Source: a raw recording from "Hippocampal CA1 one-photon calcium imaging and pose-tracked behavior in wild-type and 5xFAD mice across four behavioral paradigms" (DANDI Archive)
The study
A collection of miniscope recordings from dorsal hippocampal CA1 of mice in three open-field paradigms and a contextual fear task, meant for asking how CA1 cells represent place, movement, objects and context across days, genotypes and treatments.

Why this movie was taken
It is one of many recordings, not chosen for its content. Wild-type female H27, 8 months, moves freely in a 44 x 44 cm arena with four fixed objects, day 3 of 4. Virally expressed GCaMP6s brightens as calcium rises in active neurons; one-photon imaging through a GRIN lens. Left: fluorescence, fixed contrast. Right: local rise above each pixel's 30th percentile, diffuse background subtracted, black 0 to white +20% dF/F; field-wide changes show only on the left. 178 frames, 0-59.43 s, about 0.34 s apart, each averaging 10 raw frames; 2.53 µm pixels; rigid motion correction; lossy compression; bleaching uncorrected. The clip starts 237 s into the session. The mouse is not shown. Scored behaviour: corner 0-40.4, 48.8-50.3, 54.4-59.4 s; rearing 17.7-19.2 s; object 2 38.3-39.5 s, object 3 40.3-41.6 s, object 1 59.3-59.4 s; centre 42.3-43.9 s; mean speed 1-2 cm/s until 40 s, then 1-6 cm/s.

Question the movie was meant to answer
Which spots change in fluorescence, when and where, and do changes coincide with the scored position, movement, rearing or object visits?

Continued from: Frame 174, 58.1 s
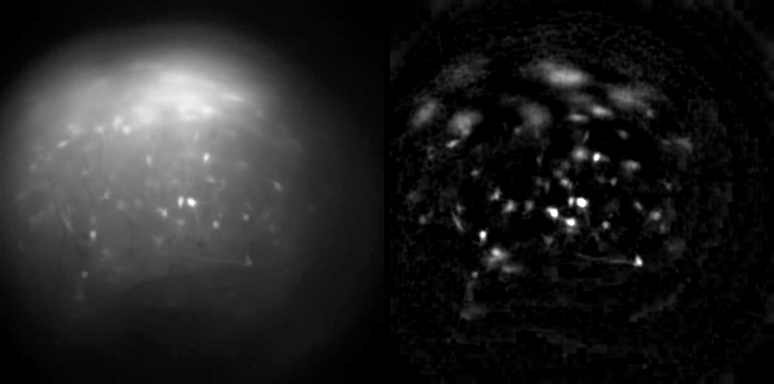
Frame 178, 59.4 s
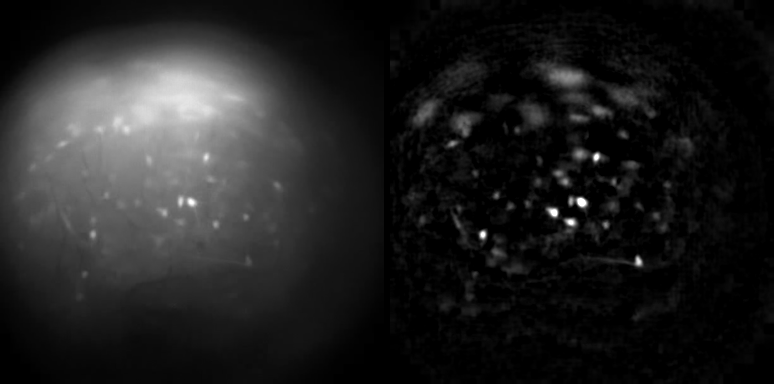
CA1 activity mostly winds down with no clear new burst as the mouse, still scored in the corner, reaches object 1 (59.3 s). The blurred lower-flank cluster fades steadily, as do several weaker sources between it and the brightest pair, and the edge patches dim more slowly. This fits calcium clearance. However, raw fluorescence across the field also falls by about 7% from 58.1 to 59.1 s, then partly recovers, and vessels look sharper by 59.4 s, so a focus shift or another field-wide change may also remove blurred signals.

The upper-central spot, the cell below the brightest pair and its neighbour stay high. Further spikes or slow GCaMP6s decay could sustain them, less securely where they overlie bright resting cells. A faint, diffuse patch beside the upper-central group appears by 58.8 s and persists, before the scored visit, possibly weak out-of-focus activity.

The clip ends too soon after contact to show a slow GCaMP6s response, so the lack of a burst does not exclude object 1 input. Across the minute, different sources take turns, but single visits cannot establish place, rearing or object tuning.

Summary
CA1 neurons, probably mostly pyramidal cells, fire sparse bursts when their inputs converge. Calcium entry brightens GCaMP6s, which then fades over seconds; the clearest isolated bursts here halve in about 1-3 s. While the mouse stayed in a corner, small groups took turns: a near-synchronous group at 1.3-2.4 s, staggered cells at 9.4-11.8 s, a lower cluster and flank source around the rear (17-19 s), an edge group at 20-22.5 s, and a close pair at 22.8-25.2 s. An upper-central source fired at 22.8 s, again at 29.2 s and most strongly from 33.2 s, then decayed slowly.

From 35.9 s, shortly before the mouse left the corner, many more spots rose. Edge populations then alternated: one flank from 39.6 s, the opposite flank at 42-44 s, the middle at 45 s, with a combined peak at 50.7 s as the mouse left the next corner along the wall. Compact bursts came at 47-48 s, 52.7 s and 55-55.7 s, mostly fading by 59.4 s. The brightest resting cell and a triangular structure stayed raised late, as fine processes sharpened and one resting soma faded from the raw image, so a lasting focus shift probably accounts for part of this change.

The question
Partly. The movie shows which sources change and when, most securely where spots rise locally with matching raw brightening and no resting cell beneath: the pair at 22.8-25.2 s, the upper-central source at 29.2 and 33.2 s, a lower pair at 39.3 s, the compact edge source at 47-48 s, the cell below the brightest pair at 52.7 s and a lower-flank cell at 23.8 and 55.1 s. Some changes fall near behaviour: a flank source starting at or just before the rear (17.5-19.1 s), the lower burst in the last moments at object 2 (39.3 s). An edge source climbs from 39.6 s, before object 3 is reached. Other bursts occurred without any scored event.

Movement has the broadest link. Raw fluorescence across the whole field follows mean speed over 2-s steps (correlation about 0.8), peaking at 41.6, 46.0 and 50.7 s in or just after the fast stretches, and the same sign appears more weakly (0.4-0.6) in another clip of this mouse and clips of two others. It also rises near 56 s at low speed and steps up at 27.9 and 31.2 s in near-rest, so speed is not the only cause, and neuropil activity, tissue motion and blood flow cannot be separated. Each object was visited once, so place, rearing or object tuning remains untested.

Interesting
1. Cells fired together (1.3-2.4 s) or within about a second of each other (22.8-23.8 s) during near-immobility. The staggered activity is fairly secure; its cause is a guess. Sharp-wave ripples or replay are possible, but synchronous CA1 ensembles outside contralateral ripples, locked to theta, have been recorded in mice exploring a new maze, both still and moving [PMC12517686]. Simultaneous field recording and a search for repeated sequences would test it.

2. The brightest resting cell and the triangular structure with its long process were near baseline at 0.0 and 25.2 s but strongly raised at 44.0-59.4 s. Refocusing is likely, since processes sharpen too and one soma loses most of its contrast by about 45 s, though a sustained active state, perhaps in an interneuron, is possible. A calcium-independent red label recorded alongside GCaMP, as dual-colour miniscopes allow [PMC12219470], focal stacks and later histology would separate these and identify the cells.

3. Neighbouring edge populations alternated, clearly at 40-46 s. Separate local sources are likely. Clustered cells sharing place input would be surprising, because two-photon imaging in freely moving mice found no anatomical clustering of CA1 place cells by firing position [PMC12933062]; mixed cells and neuropil blurred by the lens edge are the simpler guess. Source extraction across the whole session, with two-photon imaging of the same region, could tell, and repeated crossings would test place tuning.

